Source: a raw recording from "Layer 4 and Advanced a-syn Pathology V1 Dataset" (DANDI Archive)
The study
Alpha-synuclein preformed fibrils, which seed Lewy-like aggregates, were injected into mouse primary visual cortex (V1). Neuronal calcium was then imaged in vivo, in layer 4 at 3-6 months after injection and, in other mice, at an advanced stage of pathology.

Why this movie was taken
It is one of many recordings made to follow V1 activity after injection, and was not chosen for what it shows. It is a spontaneous activity run in a live Scnn1a-Cre:GCaMP8s mouse, 4 months after injection; whether this mouse got fibrils or was a control is not stated. Two-photon imaging shows GCaMP8s, a calcium indicator mainly in layer 4 excitatory neurons; it brightens when they fire and does not label aggregates. Left: fluorescence. Right: the same field as dF/F above each pixel's 30th percentile, black 0% to white +105%; fine speckle is noise and embossed edges are tissue motion. The clip covers 0-59.6 s, raw frames 385-984 of 3000 taken at 10 Hz, 4 averaged per frame (150 frames, 0.4 s apart), so brief events are blurred. Frames were rigidly aligned, downsized and smoothed, with fixed contrast. No bleaching correction is stated. Spatial scale is not recorded; the picture may be rotated or mirrored.

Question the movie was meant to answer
Which neurons in this field change in calcium signal during a spontaneous run, when, how often, and are the changes shared between cells?

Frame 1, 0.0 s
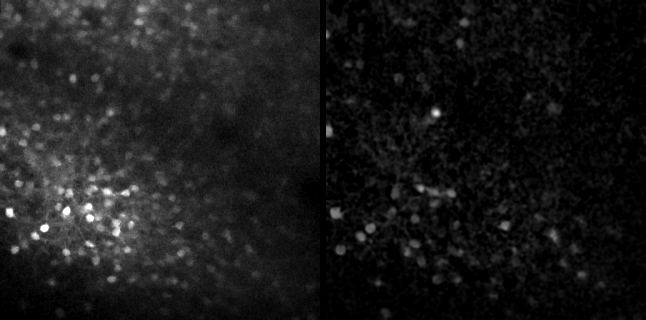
These are mostly layer 4 excitatory neurons of mouse V1, the main cortical recipients of visual thalamic input, which they amplify through recurrent connections and relay mainly to layer 2/3. Thalamic drive, local synapses, inhibition and brain state normally set their firing, even without a stimulus. Each spike opens voltage-gated calcium channels, and the calcium that enters binds GCaMP8s; its signal outlasts the spikes, so a bright soma reports recent firing. The run asks which cells fire spontaneously, how often, and whether they fire together. Fibril-seeded alpha-synuclein could disturb that balance, but this mouse's treatment is unstated and aggregates are unlabelled.

At the start, activity is sparse and uneven. A few dozen somata sit above their own baseline, most only modestly, while one at the edge of the dense cluster stands out, probably after a recent burst. Several of the cells brightest in raw fluorescence show only moderate dF/F, so their brightness partly reflects indicator level or resting calcium. Within the cluster, a band of signal links neighbouring somata, perhaps a neurite or an out-of-focus cell. The surrounding neuropil is nearly quiet, which argues against a strong population-wide event now. One frame cannot separate shared firing from overlapping decays, and uncorrected bleaching could inflate early values.

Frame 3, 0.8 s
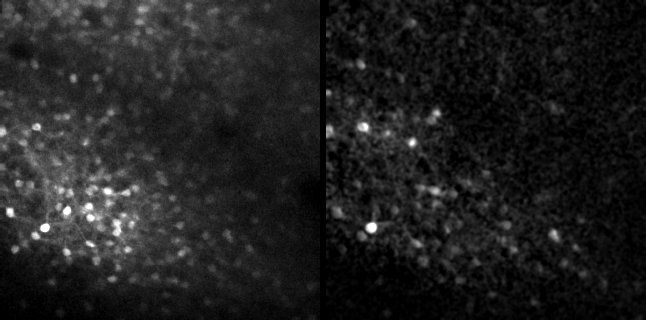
A few neurons fire while others fall silent, so active cells are turning over rather than the whole population switching on. One soma in the dense cluster jumps from modest dF/F to the top of the display by 0.4 s and stays there at 0.8 s, probably a burst of spikes. Thin processes radiating from it light up too, most likely dendrites where back-propagating spikes, perhaps with synaptic input, open calcium channels. Their outer parts fade by 0.8 s while the soma stays bright, as expected if thin branches, with more membrane per volume, clear calcium faster.

Two somata at the cluster's upper edge begin rising by 0.4 s and brighten further by 0.8 s, while the cell that stood out at the start dims, consistent with decay after earlier firing. The surrounding neuropil rises faintly, which could reflect shared input to local axons and dendrites, though out-of-focus signal or slight motion could contribute. Three near-coincident onsets do not yet establish coupling.

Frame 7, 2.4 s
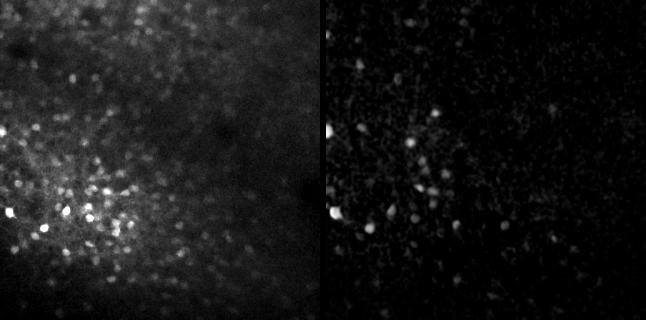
Firing passes to other neurons while the shared background activity subsides. The soma that burst earlier stays bright through 1.2 s, then dims steadily, and its dendrites are nearly undetectable by 1.6 s, consistent with buffering, pumps and calcium unbinding from GCaMP8s outlasting the spikes. One upper neuron fades after 1.2 s, but two nearby hold high signal until about 2.0 s; since GCaMP8s normally decays within about a second, they probably kept firing.

A neuron at the cluster's margin sinks to a faint level at 1.6 s, then jumps by 2.0 s with a short process lit beside it, a fresh burst rather than leftover calcium. Another at the field's edge brightens by 1.2 s and stays high. A few central somata rise modestly near 2.0–2.4 s.

The neuropil darkens by 2.4 s, suggesting shared input waned, though a slight focus shift could contribute. These staggered onsets show that overlapping bright somata need not mean synchronous firing.

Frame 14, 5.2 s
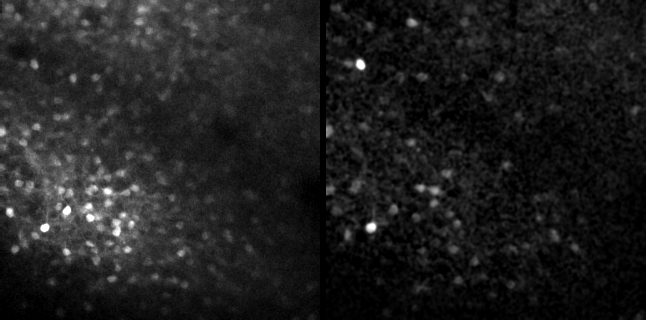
One neuron fires again and a well-separated one joins it, while the other early bursts run down. The low cluster soma that burst at 0.4 s had sunk to about a third of the display range by 3.2 s, then climbs from 4.0 s and is back near the top at 4.8–5.2 s. It has therefore fired a second burst about four seconds after the first, and the thin process extending from it lights again, probably a dendrite invaded by back-propagating spikes. A more isolated neuron outside the cluster, already at moderate signal, brightens at 4.8 s and reaches the top of the display at 5.2 s. Both gain on an elevated signal, suggesting a step up in firing rather than a start from silence.

The cluster-margin cell that fired near 2.0 s falls steadily to a dim level by 4.4 s, as expected for calcium clearance with few new spikes. The neuron at the field's edge declines more slowly, so it may still be firing at a low rate.

One central soma peaks near 3.2 s, dips at 4.0 s and recovers at 4.4 s, perhaps repeated firing, though a slight focus shift could contribute. The neuropil lifts faintly by 5.2 s, but the staggered onsets still give little evidence of a shared event.

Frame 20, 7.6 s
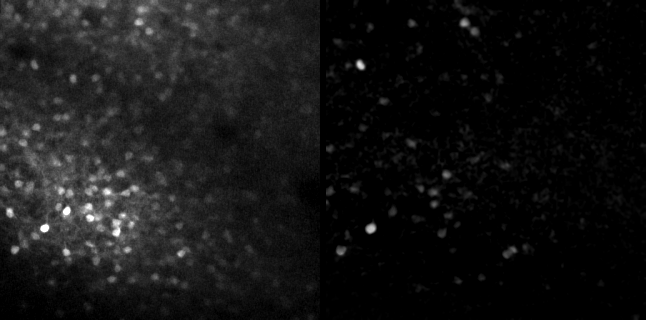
The network grows quieter overall, while a few neurons probably keep firing. The isolated neuron stays at the top of the display until about 6.4 s and is still strong at 7.6 s, more than two seconds after it got there. The low cluster soma sags by 6.4–6.8 s and then brightens again slightly at 7.2 s. Both outlast the usual GCaMP8s decay, so continued spiking is more likely than leftover calcium alone. The thin process on the cluster soma is lost by about 6.0 s, consistent with faster dendritic clearance or fewer spikes invading it.

Near the field's upper edge, one neuron rises from 5.6 s and stays active, and its immediate neighbour, fainter throughout, stands out more at 7.2–7.6 s as the background darkens. They may share input, but nothing shows a synchronous burst.

At 7.2 s a soma at the cluster's lower margin switches on from near zero and keeps most of its signal at 7.6 s. The tissue hardly shifts between these frames, so this is probably real firing. A cell farther out brightens more weakly with it, and one such match is weak evidence of co-firing. The neuropil fades, then drops sharply at 7.6 s, perhaps as shared input wanes, though a focus shift could also darken the whole field.

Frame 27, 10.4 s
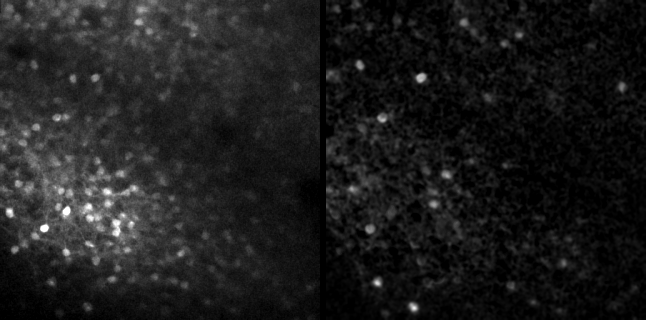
A new set of neurons fires as activity returns to the surrounding neuropil, the clearest hint of shared drive so far. By 10.4 s, one soma above the cluster and two well below it rise abruptly from near baseline, while another neuron above the cluster, faint at 9.6 s, climbs to a bright peak. A distant neuron in the sparse region is already up by 10.0 s. The onsets therefore bunch within about a second without being strictly simultaneous.

The neuropil flickers weakly at 8.8 s, then lifts across 10.0–10.4 s, most strongly within the cluster, probably as many dendrites and local axons become active. Most somata there do not brighten sharply, so any shared input probably left most below spiking threshold, though a focus shift could add to the diffuse rise.

Meanwhile, the low cluster soma and the isolated neuron keep declining slowly, and an edge cell fades almost completely. Two central somata hold moderate signal, suggesting continued low-rate firing.

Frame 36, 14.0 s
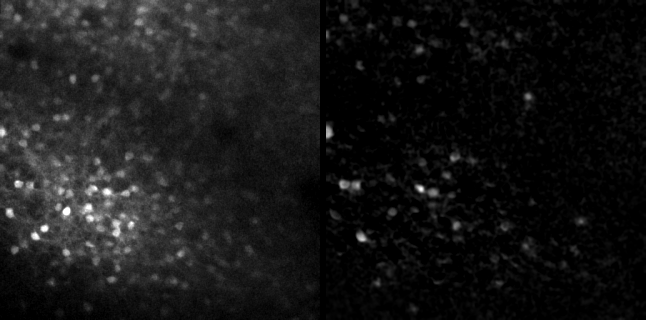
Firing shifts to a different set of neurons as the diffuse neuropil signal, still raised at 11.2 s, falls away, and two neighbours fire together a second time. The two cells below the cluster that came on at 10.4 s decay nearly to background by 11.6–12.0 s, then both rise again at 12.4 s. One of them becomes brighter than before, and both fade over the next second or so as calcium transients do. The tissue moves by only about half a pixel here, too little to hide and restore whole somata, so paired refiring is the better reading. Two joint onsets in two seconds make shared input or a connection between them plausible.

The neuron above the cluster that peaked at 10.4 s fades within about a second. At the cluster's lower margin, a soma beside the declining low cell rises at 11.2 s, has short processes lit at 11.6–12.0 s, peaks by 12.0 s and remains bright at 14.0 s, so it probably keeps spiking.

Other onsets stay staggered: a neuron in the sparse region sharpens from diffuse signal by 12.8 s, then dims, while a cell at the field's edge climbs from 12.8 s. Two adjacent somata are up together by 13.6 s and a central pair is clear at 14.0 s, suggesting local shared input without a cluster-wide event.

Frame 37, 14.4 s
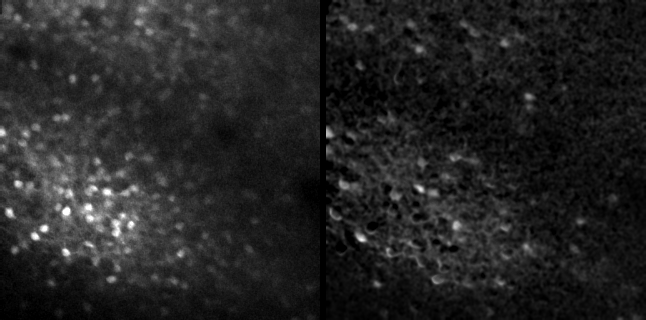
Signal rises across the whole field at once, the strongest shared change so far. Between 14.0 and 14.4 s the field gains about 13%, in the sparse region as well as the cluster. Raw somata in the cluster brighten too, typically by about 10%, while the neuropil around them gains about 17%. Because quiet cell bodies gain less than the neuropil around them, they show as dark holes.

The bright crescents fit a slight displacement, but the tissue was already offset by a similar fraction of a cell width in the preceding second, and so small a shift moves light around locally rather than adding it everywhere. The frame is also a little soft, so movement within the averaged frames or a change of depth may contribute. Real calcium entry in many dendrites and local axons is a plausible main cause. In other work V1 neuropil fluctuates coherently over at least 200 µm (PMC5519560), and running excites some layer 4 neurons, fewer in darkness (PMC5030095). Behaviour is not shown here.

The central pair and the lower-margin soma stay bright through the rise, supporting genuine recent firing. The adjacent pair near the edge dims, and one cluster soma newly appears beside a dark hole; both changes remain ambiguous.

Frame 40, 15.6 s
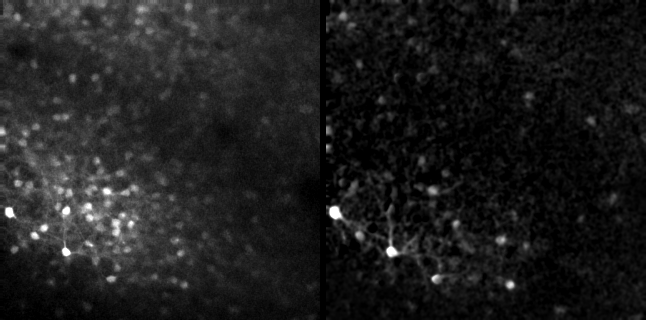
Three neurons fire strongly in succession, each from its own onset, while the field-wide signal drains away over about a second. The cluster-margin cell that fired near 2 s jumps at 14.8 s, reaches the top of the display by 15.2 s and stays there, with a short process lit beside it. A cell well below the cluster rises sharply at 15.2 s. By 15.6 s a lower-margin soma, only modestly raised 0.4 s earlier, reaches the display maximum with branching dendrites lit, probably as a burst of spikes back-propagates through them. Nearby, a soma already raised at 14.8 s brightens further and shows a process of its own, so a common input is possible, but the lags argue against one synchronous volley.

The lower-margin soma that fired earlier now dims, as does one of the central pair, while its partner persists.

The crescents are gone by 14.8 s and raw somata are crisp, yet the field is still about 11% up and falls to about 6–7% only by 15.2–15.6 s. The earlier rise therefore was not simply displacement or blur. A transient increase in calcium across the population's processes, briefly preceding these bursts, fits better, though a change in excitation or detection is not excluded. The dark somata that outlast the crescents are probably cells near baseline within brighter neuropil.

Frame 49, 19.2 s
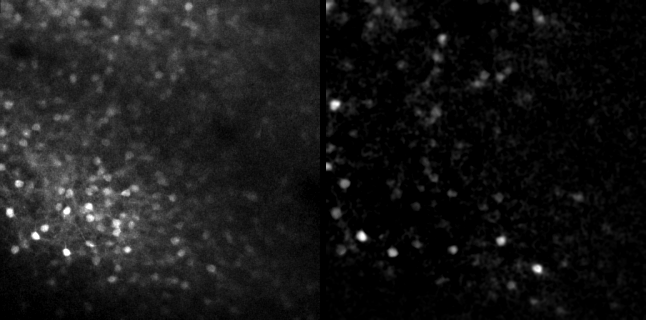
Firing passes to further neurons as the earlier bursts run down, and activity may also be spreading beyond the cluster. The outer-edge and lower-margin somata stay near the display maximum until about 17.6–18.0 s and both are clearly dimmer by 18.4 s, after bursts lasting roughly two to three seconds. Their processes mostly fade sooner, again fitting faster dendritic clearance.

At 17.2 s another low cluster soma, almost dark 0.4 s before, reaches the display maximum with dendrites radiating from it. The dendrites are gone by 17.6 s, while the soma holds until 18.0 s and is dim by 19.2 s. The lower-margin soma that fired from 11.2 s, down to a low level at 16.8 s, rises by 17.6 s and is bright from 18.0 s, a second burst. By 19.2 s two distant cells, one above the cluster and one beyond its lower margin, have newly brightened.

From 17.2–17.6 s, several neurons in the sparser region above the cluster rise with a patch of neuropil, suggesting local shared input. Their raw somata also look sharper, however, so a lasting focus shift could contribute.

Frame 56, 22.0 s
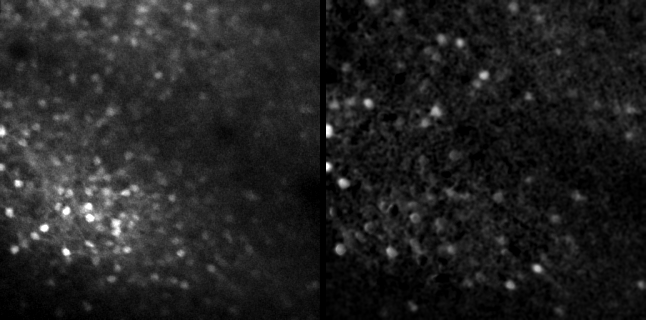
More neurons are active together than at any earlier point, although each still follows its own course. About two dozen of some 180 somata that are ever clearly active stand out at 19.6 s, and close to twenty remain so to 22.0 s, against about ten in a typical moment before. They include several cells in the sparser region and along the field's edge. A slow, shared rise in excitability or input would produce such crowding without one volley.

The cell above the cluster that was bright at 19.2 s holds until 20.0 s and dims by 20.8 s, while a nearby soma rises at 19.6 s and remains active. Between 20.0 and 20.8 s, one edge soma switches on and another, already raised, brightens. Both stay high to 22.0 s, probably through continued spiking. In the sparse region, two somata strengthen by 20.8 s and persist as some neighbours fade, and another rises at 21.2 s. These diverging time courses favour genuine firing over the focus shift considered earlier as the sole cause. The low cluster soma decays within about two seconds, while the distant lower cell declines more slowly.

At 22.0 s the field brightens by several percent with crescent-edged cluster somata and slight raw blur. Motion probably explains the crescents, but raw somata brighten as well, so a brief shared calcium rise may contribute.

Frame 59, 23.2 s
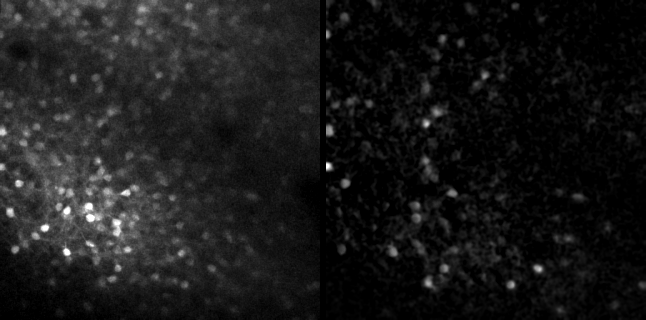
A few neurons fire in sequence as the diffuse signal collapses. The crescents vanish by 22.4 s and the raw somata and fine processes sharpen by 22.8 s, so motion within the averaged frame probably gave 22.0 s its embossed look. Raw somata had brightened with the neuropil then and have fallen back too, which motion alone does not explain, so a brief shared calcium rise remains possible.

Below the cluster, one soma emerges from background at 22.4 s, peaks at 22.8 s and is dimmer by 23.2 s, a short burst. Its close neighbour appears faintly at 22.8 s and strengthens as the first declines, so they may share input but did not fire as one volley. The central pair is also up together by 22.8 s, one member having led. A soma at the cluster's upper edge and a small group above it climb more gradually to 23.2 s; returning focus could contribute there.

In the sparse region, one soma fades by 23.2 s while another brightens beside an already active cell. The two brightest edge neurons stay high, probably still spiking. Activity thus remains local and staggered.

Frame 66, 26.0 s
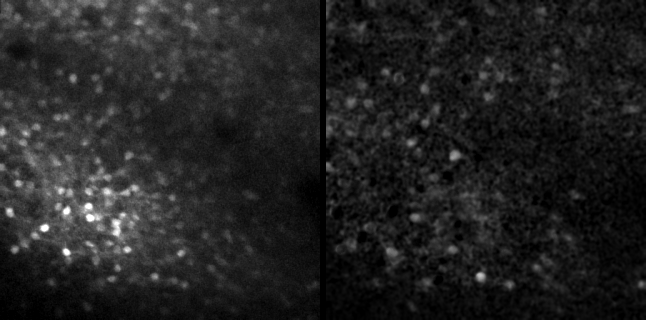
Two widely separated neurons take over as the most persistent firers while most earlier activity runs down. A soma above the cluster and one below it are both barely detectable at 24.0 s, bright by 24.8 s and still strong at 26.0 s, so they probably keep spiking. Their onsets nearly match, but one such match could be chance.

The central pair separates: the lower soma brightens at 23.6 s and holds until about 25.2 s, while its partner fades by 24.0 s, so any shared input did not hold their firing together. The two bright edge neurons finally decay by 24.8 s. The small group at the cluster's upper edge peaks near 24.0 s and then weakens, and two adjacent low cluster somata are up together only briefly near 25.2 s.

At 26.0 s the neuropil brightens across the field, but dark somata and raw blur accompany it, so motion or defocus probably contributes; this is not good evidence of a population-wide event.

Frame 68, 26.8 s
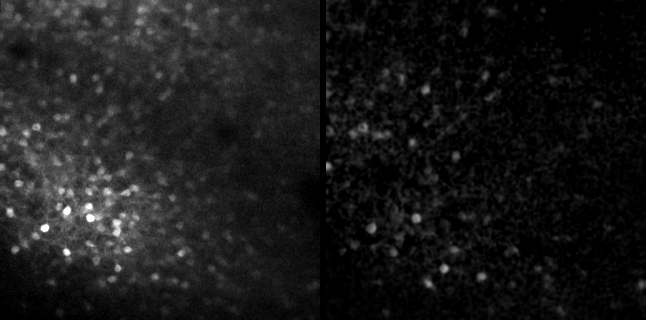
The diffuse signal drains away while a few neurons start firing, so the field-wide rise at 26.0 s did not mark a sustained population event. The neuropil darkens stepwise to 26.8 s as raw somata and fine processes sharpen, again pointing to motion or defocus, though waning input could add to the fall.

Against that falling background, one soma in the lower cluster and another just below the cluster, both faint at 26.4 s, are clearly bright at 26.8 s, probably from new spikes. A close neighbour of the latter was already up at 26.4 s, so the two may share input, but one led. Several adjacent somata near the field's edge also rise together by 26.8 s; local shared drive is possible, but returning focus could help reveal them.

The persistent soma above the cluster holds through 26.4 s and then drops, whereas its counterpart below dims more gradually. Their diverging decays weaken any case for lasting coupling.

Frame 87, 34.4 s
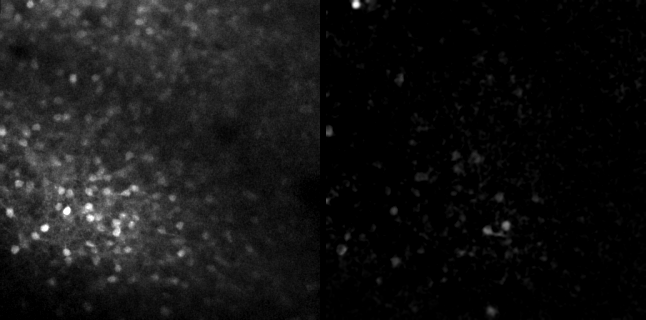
Firing passes through a chain of single neurons, then the population falls to its quietest state so far. In the lower cluster, one of the two somata that rose at 26.8 s strengthens by 28.0 s while the other fades. A lower-margin soma peaks with it and is nearly lost by 29.2 s, a brief burst. Two neighbours at the cluster's outer edge then fire in turn: one is brightest at 29.2 s and declines, while the other reaches the display maximum by 32.0 s, holds at 33.2 s and is much dimmer at 34.4 s. By then a third soma beside it has appeared with a thin lit process, probably a dendrite.

Diffuse neuropil signal persists from 28.0 to 32.0 s, then collapses by 33.2 s. Raw somata remain recognisable, so waning shared input is plausible, though a small depth shift could contribute. A distant edge neuron nevertheless reaches the display maximum by 33.2 s and stays bright, so local firing continues without a strong shared background.

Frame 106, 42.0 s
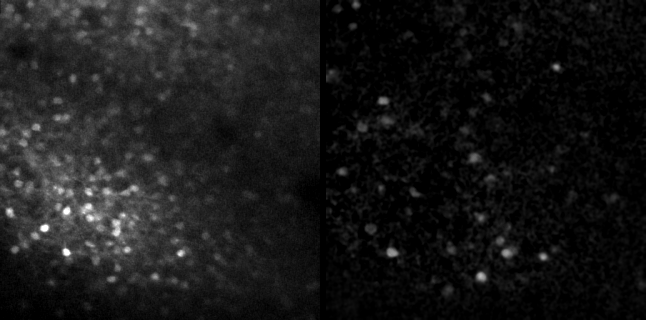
Activity recovers from its quietest point through separate, overlapping bursts rather than a population volley. Only a handful of somata stand out at any moment until about 36.8 s, after which the number climbs back toward ten. The two outer-edge neurons fade by 36.8 s. A lower-margin cell rises at 35.6 s, peaks at 36.8 s and dims. Several somata on the flank of the cluster nearest the field's edge are modestly raised together at 35.6 s, which hints at local shared input, but they soon lapse.

A cell at the cluster's far margin reaches the display maximum at 38.0 s, remains there to 39.6 s and has largely decayed by 40.8 s, as expected once a strong burst ends. The lower-margin soma that burst at 15.6 s fires again from about 38.4 s, peaking at 39.2–39.6 s, with the same thin ascending process lit, probably a dendrite invaded by spikes. The process is lost by 40.8 s, while its soma still holds about half its signal and stays up to 42.0 s. An outer-edge neuron that fired near 29 s has been active again since 36.8 s. Both probably kept spiking. The long-active field-edge neuron finally runs down.

By 42.0 s cells below and beyond the cluster, and in the sparse region, have strengthened after starting at different times. Neuropil lifts only weakly and patchily, so shared drive remains unproven.

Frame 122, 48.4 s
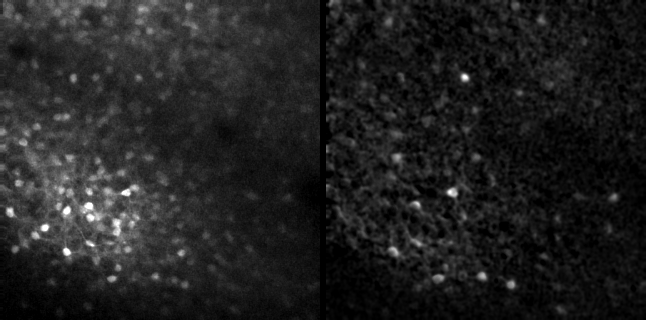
Tissue motion interrupts the view of the layer 4 population, but several neurons still fire separate bursts strong enough to stand out. At 43.2–44.0 s many somata shrink to small crescents on a dark background, so that near silence is not good evidence that the whole network stopped. Two lower-margin neurons stay bright through it; one fades by 46.4 s while the other persists, and their divergence argues against lasting joint drive.

A central soma reaches a high signal by 45.2 s, holds at 46.4 s and is lost by 48.4 s, a burst followed by clearance. A neuron above the cluster is up over much the same period, a hint of shared input from only one match.

At 48.4 s one soma at the cluster's outer edge and another in the sparse region are near the display maximum, both probably new bursts. The neuropil rise from 47.2 s comes with dark somata and crescent edges, then sharper raw processes at 48.4 s, so displacement or refocusing probably contributes.

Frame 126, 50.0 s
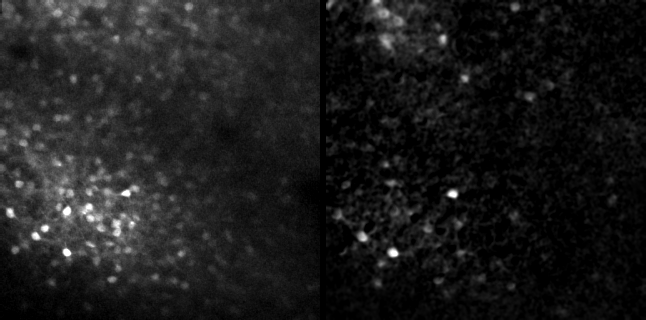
A lower-margin neuron fires a strong burst as signal across the whole field reaches its highest level so far. The margin soma, modest at 48.4 s, reaches the display maximum at 48.8 s with two processes lit, probably dendrites invaded by back-propagating spikes. This is its third clear burst, after those at 15.6 and 38–40 s, and the same ascending process lights each time. The processes fade at 49.2 s and are lost by 49.6 s, but the soma stays bright to 50.0 s, so spiking probably continued. A neighbour climbs gradually, lagging the burst, while the outer-edge cell that fired at 14.8 s peaks at 48.8 s and fades within about a second. The outer-edge neuron bright at 48.4 s stays high throughout.

The field is up about 13–15% at 48.8–49.2 s, in dense and sparse regions alike. Raw somata brighten by about 10% and keep their contrast, so defocus does not explain it. Shared activity in dendrites, axons and some somata is plausible, though a change in excitation cannot be excluded. It falls to about 4% by 50.0 s.

Above that background, several somata and a patch of neuropil in the sparser region rise together at 49.2 s and persist at 50.0 s. The patch lies where one rose near 18 s, which supports locally shared input. The cells below the cluster and the sparse-region neuron bright at 48.4 s run down.

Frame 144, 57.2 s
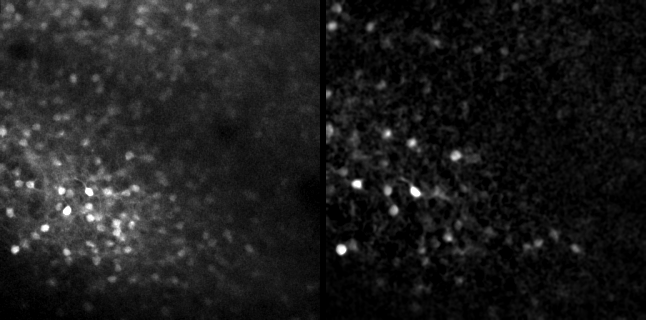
Layer 4 activity passes through another relay of single-cell bursts, is cut by a brief field-wide low, and then gathers into a looser group inside the cluster. The outer-edge and lower-margin neurons run down over several seconds. A central soma, up from 50.4 s, stays at the display maximum from about 52.0 to 53.6 s with a short process lit at 52.4 s, probably a spike-invaded dendrite. It then declines slowly but remains visible at 57.2 s, so some firing probably continued. Two cells at the field's border rise and fall over the same period, hinting at shared input, though motion at the border could contribute.

The sparse-region group fades by 54.8 s. The field swings from about 8% above baseline at 53.6 s to about 10% below it at 54.4 s, and few somata stand out. Within the next 0.8 s some sixteen somata brighten, most of them quiet just before, including a lower-margin cell that begins a sustained burst. No earlier bunching of onsets is as tight, and it suggests a brief shared pause and release, though part of the swing could be optical.

By 57.2 s the central soma that burst near 45–46 s, modest at 56.0 s, reaches the display maximum with a curved process lit. Another strengthens and two upper-edge somata appear. This suggests locally shared drive, but most neighbours stay quiet, and another upper-edge cell led.

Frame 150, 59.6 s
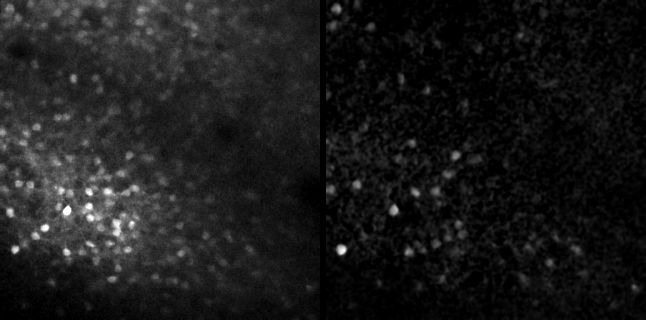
The loose cluster group breaks up as each neuron's calcium clears, so any shared drive was brief. The soma with the curved process loses the process first, by 57.6 s, then falls to about half within the next second, again fitting faster dendritic clearance. Two upper-edge somata fade almost together by 58.4 s, while a third declines slowly. The lower-margin neuron stays near the display maximum to 59.6 s, about five seconds after its onset and with small dips and recoveries, so it is probably still spiking.

As diffuse neuropil signal falls at 58.4 s, a low cluster soma begins to rise, peaks at 58.8 s and has lost about half its signal by 59.6 s, a brief burst. A cell touching a steadily active central neuron appears at 58.0 s and is lost by 59.2 s, while its partner persists.

Across this minute, single-neuron firing is sparse and mostly staggered, but it is not independent. The number of active somata swings slowly, from two to four near 33–37 s to about two dozen near 20 s, and diffuse signal rises and falls across the whole field. No single volley recruits most cells. With treatment unstated, this pattern cannot be attributed to alpha-synuclein pathology.

